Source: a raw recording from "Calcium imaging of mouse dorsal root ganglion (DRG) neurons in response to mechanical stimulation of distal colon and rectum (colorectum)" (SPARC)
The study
The authors keep DRGs connected to the distal colon and rectum (colorectum) ex vivo, in Krebs solution at 32–34°C, and record neurons during mechanical and chemical stimulation of the colorectum, to characterize colorectal afferents and locate them among the ganglia.

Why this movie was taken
It is one of many recordings made to survey responses ganglion by ganglion, not chosen for what it shows. It films the L6 DRG of a female mouse (18.2 weeks, saline group). VGLUT2 sensory neurons express GCaMP6f (brighter when calcium rises); widefield. The stimulus, read from the file name, is probably graded colorectal distension (15 to 60 mmHg); onset times are not recorded. Only a small share of a ganglion's neurons serve the colon. Top: fluorescence as deposited, reduced in size. Bottom: same field, aligned, each spot's rise over its baseline relative to its surroundings (black none, white 4%), lightly smoothed; it hides field-wide changes, and movement, focus shifts or debris can light it up. Rings or crescents there during tissue shifts are probably dust. 175 frames over about 35 s (timing taken from this mouse's other recordings), one in 12 kept, so brief events can be missed. Scale not recorded.

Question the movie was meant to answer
Do any neurons in this ganglion change their calcium signal during the recording, and if so which, when and how?

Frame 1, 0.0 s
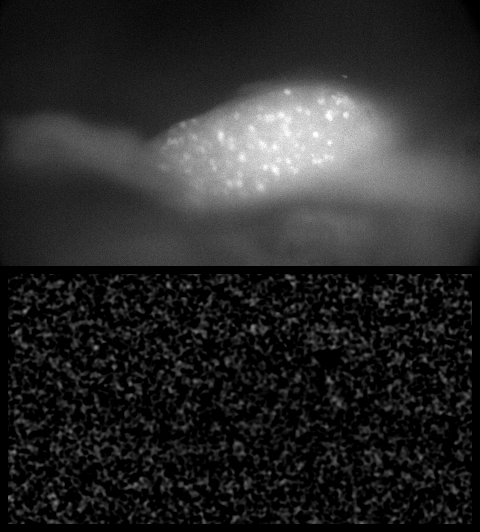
The L6 ganglion holds the cell bodies of sensory neurons, each sending one axon branch to the periphery and another to the spinal cord. Here dozens of somata stand out as bright spots in a hazy swelling, with a nerve or root trunk continuing from each end. The haze is probably out-of-focus fluorescence from deeper VGLUT2 neurons and axons. Since GCaMP6f is restricted to VGLUT2 neurons and only near-surface cells are sharp, this is a partial sample of the ganglion.

In colonic afferents, stretch of the gut wall opens mechanosensitive channels in the endings. Spikes travel to the ganglion and can invade the soma, where voltage-gated calcium channels admit calcium and GCaMP6f brightens. Distension, if that is the stimulus, would test which few of these neurons serve the colorectum and at what pressure they fire; earlier work in this preparation used 15, 30, 45 and 60 mmHg for 5 s each [PMC6513768].

For now the ganglion looks quiet. Resting brightness differs between somata, but this reflects expression, depth and resting calcium as well as activity, so bright cells need not be firing. The rise map shows only faint speckle, with no distinct soma-shaped signal. A dark patch near the upper margin is below the map's baseline. If that baseline draws on the whole recording, cells at rest could look dark there, so the patch is not evidence of debris or of neurons falling silent.

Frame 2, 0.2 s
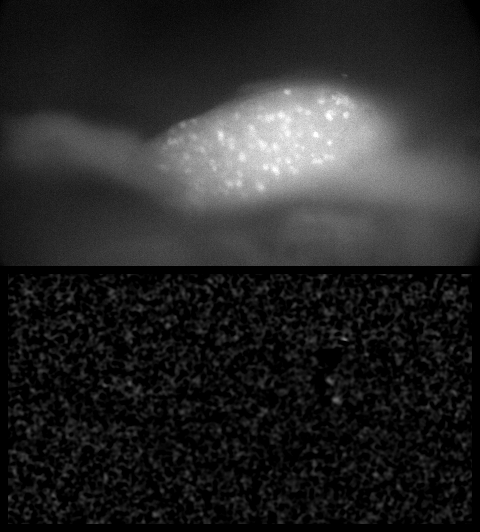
The ganglion stays quiet, including its upper end, where two small patches below the dark area now stand out from the speckle. They look like weak calcium rises of a percent or two in one or two neurons, but the raw fluorescence at both places is level. The difference lies in the map's baseline: a spot whose resting brightness sits slightly above that baseline shows as a steady patch without any cell firing. Both were faintly hinted at in the first frame and are clearer here because the speckle has dropped.

The dark area is equally steady in the raw signal, so its cells are simply at rest. The streak above the ganglion coincides with a loose speck outside the tissue, so it is debris. A neuron that fires should brighten in place against its own earlier level and then decay as calcium is cleared, and no cell does so yet.

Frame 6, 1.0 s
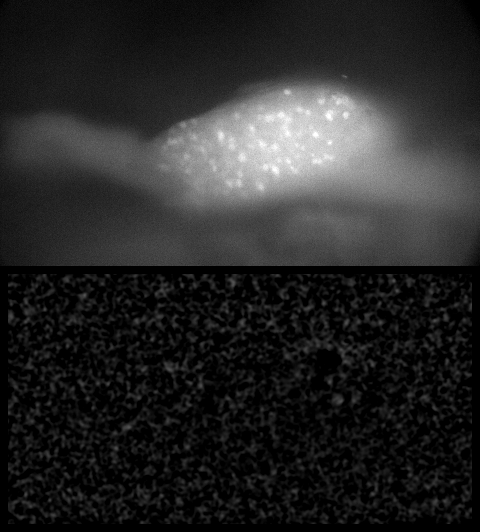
No neuron has produced a calcium transient in this first second. The two patches near the ganglion's upper end look weaker, one sinking almost into the speckle, but raw fluorescence at both places is unchanged within about 1%, so this is noise in the map rather than GCaMP6f decaying after spikes. The ganglion itself has not moved measurably, so tissue shift does not explain the flicker either, nor the rounder outline of the neighbouring below-baseline area.

The other visible somata hold their resting brightness, so nothing yet suggests an afferent response. Either distension has not begun, or these neurons do not serve the colorectum or have not reached threshold. The stillness favors the first, because filling the gut would probably tug on the attached nerve and move the ganglion slightly.

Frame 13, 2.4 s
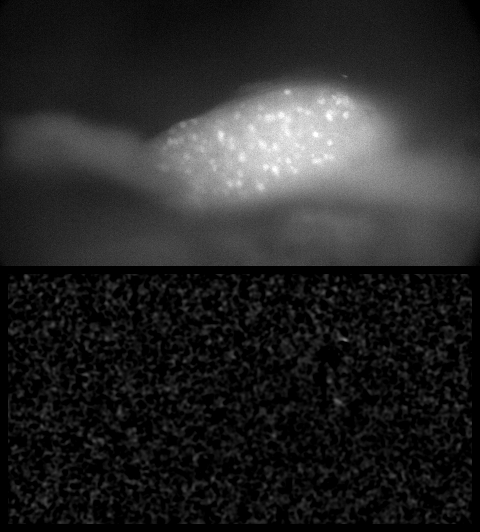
The ganglion's neurons remain quiet through 2.4 s, with no soma brightening and then decaying as it would after a burst of spikes. The patch in haze near the upper end persists and flickers between a blob and a short streak, but its raw fluorescence is level, so it is a steady feature of the map and not a deep neuron firing. The fainter patch above it is also unchanged, as are the cells under the below-baseline area.

The ganglion is still in the same place, so movement is not producing these changes; they are within the noise. The streak at the loose speck outside the tissue has returned and is debris.

Silence here, with the tissue motionless, fits a pre-stimulus period best. Pressure below threshold, or few colorectal afferents among the visible cells, cannot be excluded.

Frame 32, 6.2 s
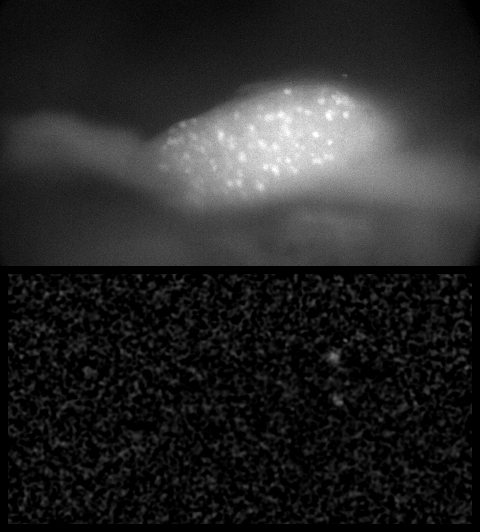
A neuron at the ganglion's upper margin starts firing at about 5.0 s, and a blurred neighbour on the side of the bright-soma cluster joins it. In the raw fluorescence the marginal soma climbs to roughly 10% above its earlier level by 6.2 s and the neighbour to about 6–7%, as spikes open calcium channels and GCaMP6f brightens. The rise map shows only about 2% because these cells began below its baseline; the dark patch was these cells at rest.

The ganglion shifts by a small fraction of a cell width at about 4.8 s, just before the rise. That shift alone would change the marginal soma by about 2%, and nearby sharp somata stay within 1–2%, so movement does not account for the signal. Two other distension recordings of this ganglion move at the same moment, so this is probably the first pressure step tugging on the nerve. In a fluid-flow recording the neighbour also brightens at this time, while the marginal soma does not stand out from its surroundings.

The lower patch in haze shows no rise in raw signal. Most other neurons remain quiet.

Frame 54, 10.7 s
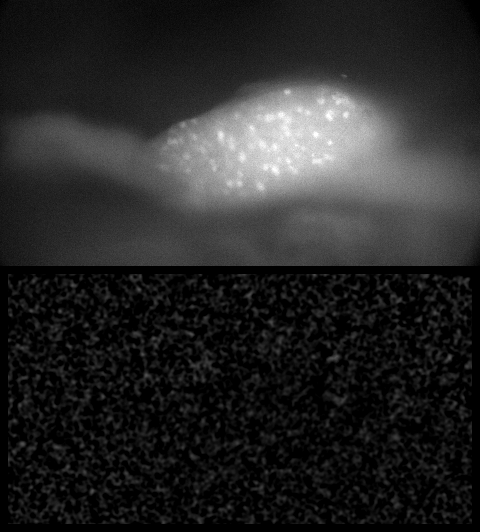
The marginal neuron held its calcium high for several seconds and is now clearing it. Its raw signal reached about 14% above rest and stayed at 10–14% until about 9.7 s, then fell to roughly 6% by 10.7 s. The blurred neighbour held 6–8% and fell to about 4–5%. Repeated spikes would maintain such a plateau; when they stop or slow, pumps and buffers clear the soma over about a second.

The ganglion slips back toward its starting position between 9.5 and 10.3 s, as the fall gathers pace. A shift held from about 4.8 to 9.6 s matches the 5 s pressure steps used earlier in this preparation [PMC6513768], so release of the first distension is the likeliest reason both cells dim together. The motion itself would alter the marginal soma by only about 2%.

The map's changing outline, from blob to oblique shape and back, reflects two adjacent cells of different strength seen close to its noise. Most other somata stay near rest. Responding to what is probably the lowest pressure would make these low-threshold afferents.

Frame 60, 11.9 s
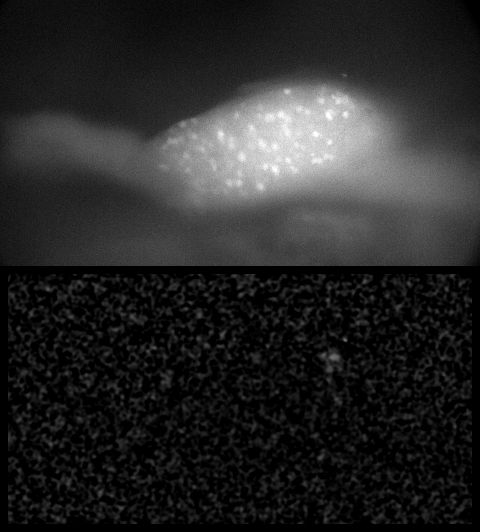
The marginal neuron is firing again. Its calcium had fallen to about 3–4% above rest by 11.1–11.3 s and then climbs to 12% by 11.9 s, fast enough for a fresh train of spikes loading the soma. The blurred neighbour also turns upward, from about 3% to 6%, and a point further into the ganglion beside the bright-soma cluster reaches about 3%, a possible third neuron. The lobes in the rise map are these separate cells.

The ganglion shifts again at about 11.2 s, farther than the first time, and the calcium rise follows within a few tenths of a second. The shift alone would change the marginal soma by about 3%, so it cannot produce this rise. A second, larger displacement about 6.5 s after the first fits a second pressure step, stretching the same endings again after a short rest.

The loose speck outside the ganglion flickers with the movement and carries no calcium signal. The lower patch in haze stays flat, and most other neurons remain quiet.

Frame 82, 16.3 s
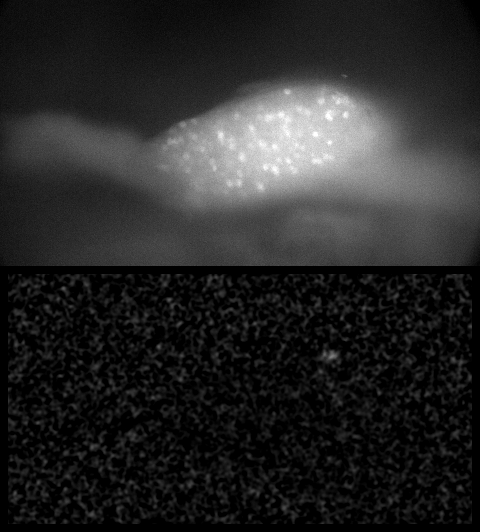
The marginal neuron fires through what is probably the second pressure step, strongly at first and then less. Its raw signal peaks at about 19% above rest near 13.1–13.3 s and sags to 13–15% by 16 s while the ganglion stays displaced. A decline during a held stimulus is what adaptation of a stretch-sensitive ending would produce, as its spike rate falls and clearance gains on calcium entry. The compact bright point in the rise map is this soma, and the broader patch beside it is the neighbour, at 6–9%.

The inner point beside the bright-soma cluster peaks at 5–6% near 12.9 s and drops to about 2%, consistent with a third neuron giving a short burst at the onset.

The ganglion slips back at about 16.2 s, 5 s after it moved, so the pressure has probably just been released; the marginal soma is still at about 13%. Motion predicts only about 3% there, and the nearby sharp somata stay within 2% of rest. Most of the ganglion remains quiet.

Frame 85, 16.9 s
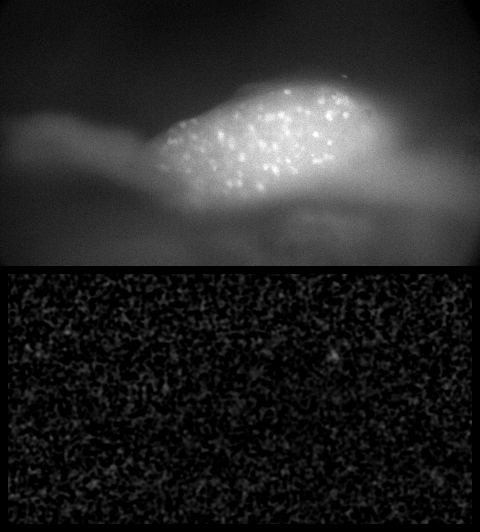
The marginal neuron is clearing the calcium it gained during the second plateau. Between 16.3 and 16.9 s its raw signal falls from about 13% to 8% above rest, just after the ganglion slipped back at about 16.2 s. Fewer spikes now reach the soma, so pumps and buffers outpace entry and GCaMP6f dims. The several seconds of raised calcium before this were sustained firing during a held stimulus, so the duration need not fit a single short burst.

The blurred neighbour keeps about 6%, so the two cells do not fade equally. That explains why the patch in the map loses its outer lobe first; the ganglion is nearly still over this interval, so a shift is not needed.

Faint spots along the attached nerve trunk at 16.9 s are no stronger than the speckle elsewhere. Most other neurons stay quiet. The fall so soon after the tissue's return supports a response to distension, although pressure itself was not recorded.

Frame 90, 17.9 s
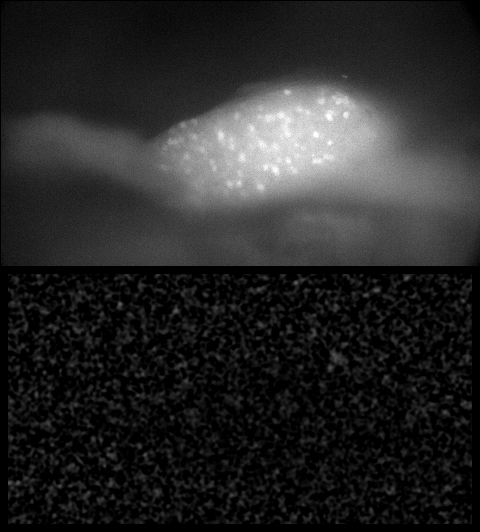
The marginal neuron approaches the low point between bouts. Its raw signal keeps falling, from about 8–10% to 4–5% above rest by 17.7–17.9 s, and the blurred neighbour drops to about 3–5%. Clearance over a second or more without a return to the starting level suggests either that some firing continues or that calcium from a long train leaves the soma slowly. The dip and partial return in the map are within its noise and follow neither a new burst nor a sharp focus change.

The ganglion moves again at about 17.8 s, after a rest of roughly 1.5 s like the previous one. If each displacement marks a pressure step, the third has just begun, and the marginal cell has not yet answered.

The faint spots along the nerve trunk did not persist, which confirms them as noise. Most other visible somata hold near their resting brightness.

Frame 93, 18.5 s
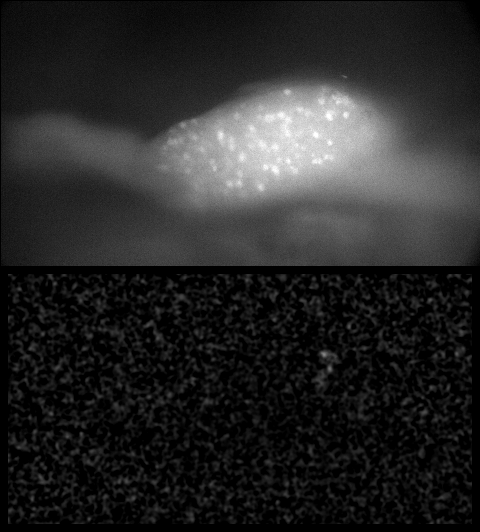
The marginal neuron fires again, for the third time. From about 5% above rest at 17.9 s its raw signal reaches 10% at 18.1 s and nearly 15% at 18.5 s, as renewed spikes reload the soma with calcium. The inner point beside the bright-soma cluster brightens to about 4–6%, so a third neuron has probably been recruited with it. The diffuse tail into the ganglion may be a deeper cell.

The ganglion had moved at about 17.8 s, immediately before. That movement predicts a change of under 1% at the marginal soma now, and both points stay at fixed positions, so firing explains the signal and the arc in the map is two or three neighbours of unequal strength. The blurred neighbour, prominent before, rises little this time and stays near 3–5%, perhaps because its endings adapt or its indicator is fading.

Three displacements about 6.5 s apart, each followed by firing in the same soma, fit stepped distension. The rest of the ganglion shows little recruitment.

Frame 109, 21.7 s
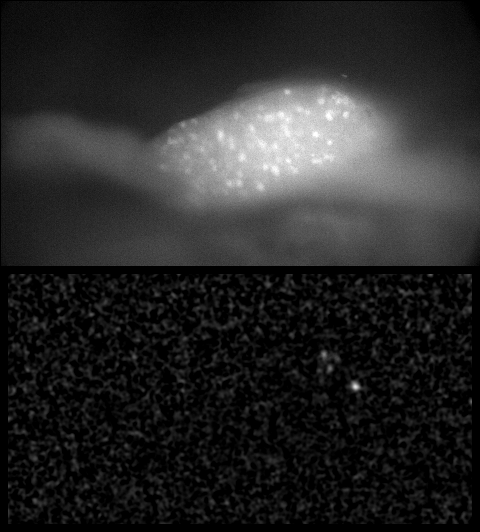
A neuron in the haze beside a bright soma, just below the cluster, begins firing near 20.9 s. Its raw signal goes from rest to 3–4% by 20.9–21.1 s and about 6% by 21.5–21.7 s, in one compact round spot, as spikes invade the soma and calcium enters. Movement predicts well under 1% at this place and the bright soma next to it stays within about 1%, so this is a calcium rise. The true change may be larger, since out-of-focus haze dilutes it.

This cell starts about 3 s into the third displacement and gave no response during the first two. A high-threshold afferent, or one recruited slowly as the gut wall yields, would behave this way. In another recording of the same distension series, the same position brightens at about the same time.

The marginal neuron held 15–18% until 21.1 s and then slipped to about 13%, so it is still firing, perhaps adapting. The inner point remains near 4%. Most other neurons stay quiet.

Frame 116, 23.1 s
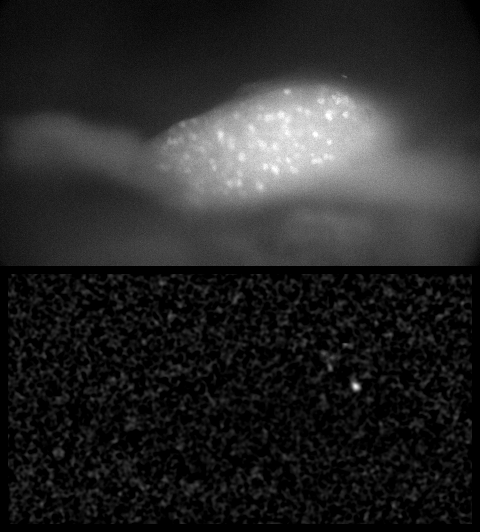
The neuron beside the bright soma keeps firing, at a varying rate. Its raw signal peaks at about 9% above rest at 21.9–22.5 s, dips to about 5% at 22.9 s and is back near 8% at 23.1 s, always in the same place. Spikes that keep opening calcium channels explain this better than slow clearance, which could not make the signal climb again. The map is at its ceiling here and hides these changes.

The marginal neuron also remains loaded, at 11–13%, although the map shows it weakening toward the speckle. The inner point holds about 4–6%.

The ganglion moves abruptly at about 22.6 s, nearly 5 s after the third displacement began, so the pressure step has probably just ended. The dip at 22.9 s may follow that release or be part of the cell's own irregular firing; none of the three cells has yet cleared its calcium. Most other neurons remain quiet.

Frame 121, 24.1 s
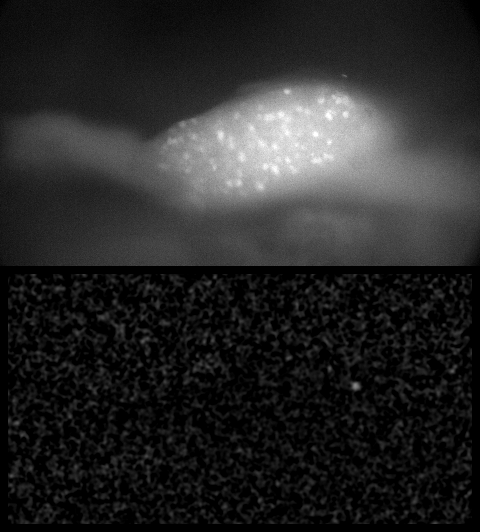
All three active neurons near the ganglion's upper end are losing calcium together. The one beside the bright soma falls from nearly 9% above rest at 23.3 s to about 4% at 24.1 s, the marginal one from about 11% to 5%, and the inner point from about 5% to 2%, each in its own place. This is decay as a calcium transient should show: fewer spikes admit less calcium, pumps and buffers clear the soma, and GCaMP6f dims.

The shared timing has a likely cause, because the ganglion moved at about 22.6 s as it did at the ends of the earlier displacements. Release of a pressure step would remove the drive to all three endings at once, with the marginal cell dimming first and the others about a second later. The position is nearly steady through the fall itself, and motion predicts only about 2% at the marginal soma and less elsewhere, so a common shift cannot account for it.

Most other neurons stay quiet.

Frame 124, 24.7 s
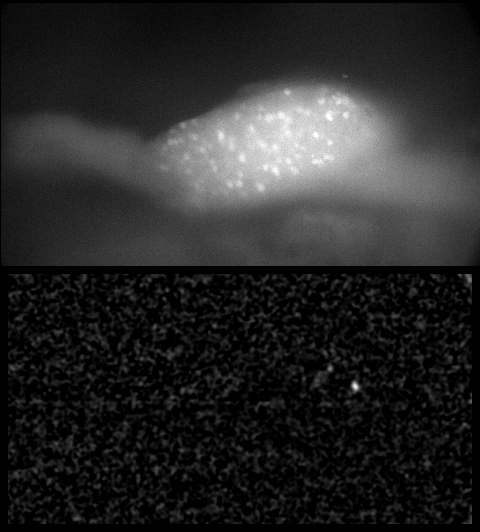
All three neurons near the ganglion's upper end resume firing together. The one beside the bright soma rises from about 3% above rest at 24.3 s to 6–7% by 24.5–24.7 s, the marginal one from about 5% at 24.1 s to 11%, and the inner point from about 2% to 6%. Renewed spikes add calcium before any soma had fully cleared its load.

The ganglion is displaced again at about 24.3 s, the fourth displacement at intervals of about 6.5 s, and the rises begin within a few tenths of a second. Movement at this moment predicts a slight dimming of the marginal soma and almost nothing at the other two, so these are calcium rises. A common drive to several afferents is therefore likelier than separate spontaneous bursts, and a fourth pressure step is the obvious candidate, though pressure was not recorded.

The neuron beside the bright soma took about 3 s to respond to the third displacement but answers this one at once, as expected if the new step starts above its threshold. Most other neurons stay quiet.

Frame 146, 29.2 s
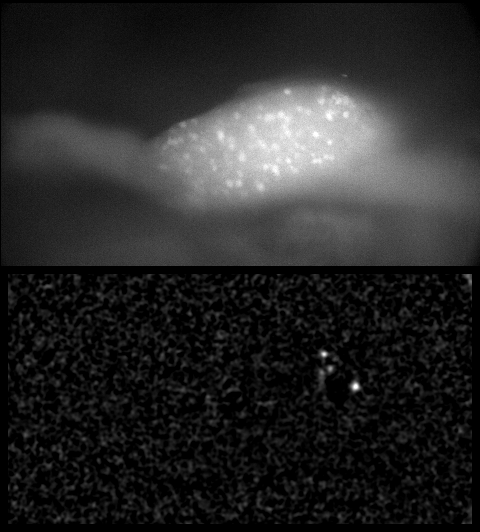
The marginal neuron and the one beside the bright soma fire throughout the fourth displacement, at their highest levels so far. The marginal soma reaches about 18% above rest by 25.3 s and holds 16–21% through 29.2 s. The other reaches about 12% at 25.3 s and then varies between about 6 and 11%. Repeated spikes reloading each soma with calcium are needed for plateaus of about four seconds. This is the marginal cell's fourth bout, not a new start.

The inner point holds about 3–8%, more than movement could produce, so it is probably a third neuron with a weaker or blurred signal. The streak beside it may be a deeper cell. The blurred neighbour of the marginal cell stays near 5%.

The marginal cell answered every displacement, while the cell beside the bright soma answered only the last two. If the displacements are rising pressure steps, these are the patterns of a low-threshold and a high-threshold afferent [PMC6513768]. Other visible somata stay near rest.

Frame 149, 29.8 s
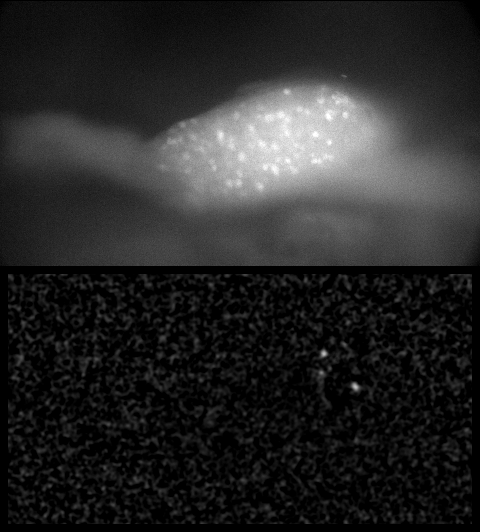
Both strongly active neurons near the ganglion's upper end begin to lose calcium. Between 29.2 and 29.8 s the one beside the bright soma falls from about 8% to 5% above rest and the marginal one from about 18% to 16%; the inner point drops from about 6% to 3%. Firing has probably slowed, so clearance outpaces calcium entry, but no cell except perhaps the inner one is near rest.

The ganglion's position changes abruptly at about 29.4 s, 5 s after the fourth displacement began, so the common cause is probably release of the pressure step. Motion predicts changes of no more than 1–3% at the marginal soma and under half a percent at the other, so it does not explain the fall. The elongated spot and the streak that lengthens into a curve may owe something to the movement, as does the loose speck lighting up outside the tissue.

No other neurons are recruited.

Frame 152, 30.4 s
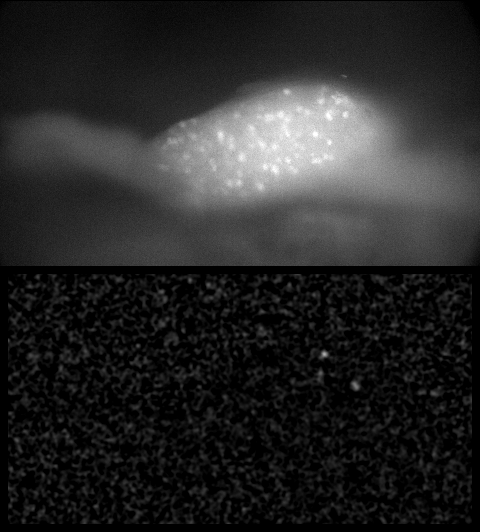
The two strongly active neurons are now diverging. The one beside the bright soma falls to about 3% above rest by 30.2–30.4 s, so it has probably almost stopped firing, while the marginal one still holds 13–16%. The inner point is down to about 1%. With fewer spikes, calcium clearance outpaces entry; the marginal soma either keeps firing at a reduced rate or clears its larger load more slowly.

The unequal dimming shows that this is not one common focus shift. It also fits a difference in threshold: as the gut relaxes after a pressure step, an afferent that needs more stretch should fall silent before one that needs less.

The curved streak breaks up, leaving a small smear near the inner point, so movement probably contributed to it. A faint partial ring outside the tissue is probably dust. Most other neurons stay quiet.

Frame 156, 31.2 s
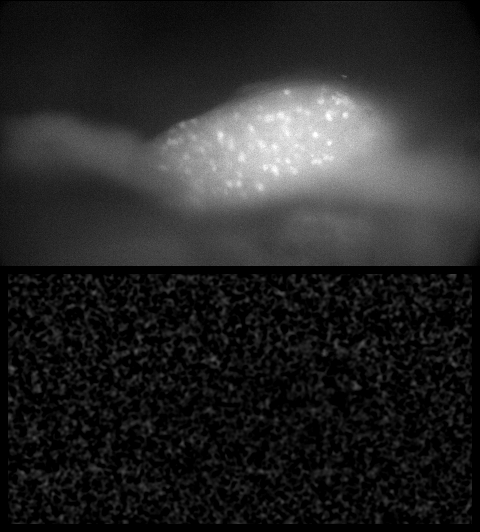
The neuron beside the bright soma has returned almost to rest, while the marginal one is only part of the way down. The first falls to about 1% above its starting level by 31.2 s, and the inner point is already at rest. The marginal soma holds 13–14% through 30.8 s and drops to about 10% by 31.0–31.2 s. All dim in place, as expected when spikes become fewer and pumps and buffers clear the calcium.

The map, whose baseline is too high for the marginal cell, makes it look almost lost in speckle. In the raw fluorescence it still carries about half of its peak signal, so the two cells do not end together and the divergence at 30.4 s continues.

No further firing bout has followed the end of the fourth displacement at about 29.4 s. The marginal cell's slow decline could be continued firing as the gut relaxes or slow clearance after a long train. No other neuron is recruited.

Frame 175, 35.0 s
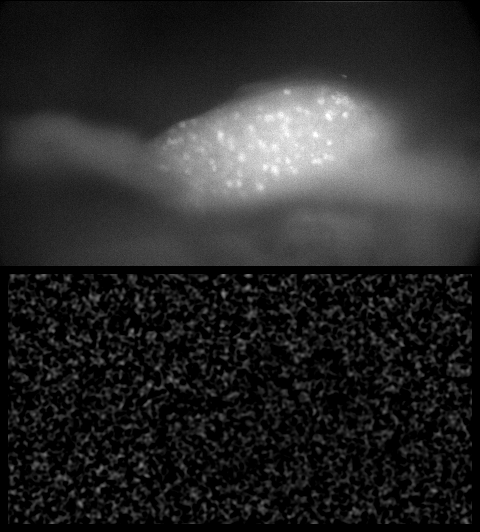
The marginal neuron fires one more brief burst, at about 32.0 s, while the neuron beside the bright soma stays at rest. The marginal signal had declined to about 8% above its starting level by 31.6 s; it jumps to about 17% at 32.0 s and falls back to 9% by 32.6 s. A rise within 0.4 s and decay within about half a second is the form expected of GCaMP6f after a few spikes. The compact point in the map at 31.8–32.4 s is at this soma, and no other cell brightens with it.

This burst follows the fourth displacement's end by more than two seconds, so it may be an afterdischarge, a spontaneous burst or a response to a gut contraction. The marginal soma then drifts down to about 6–7% at the end, not fully to its first level.

The below-baseline patch at 33.0 s is the blurred neighbour back at rest, and the flare at 34.4 s is the loose speck. The stronger speckle at 35.0 s covers tissue and bath alike and is noise.

Overall, four bouts of firing follow four tissue displacements, with cells joining at different steps. Colorectal distension is the likely drive, although pressure was not recorded.

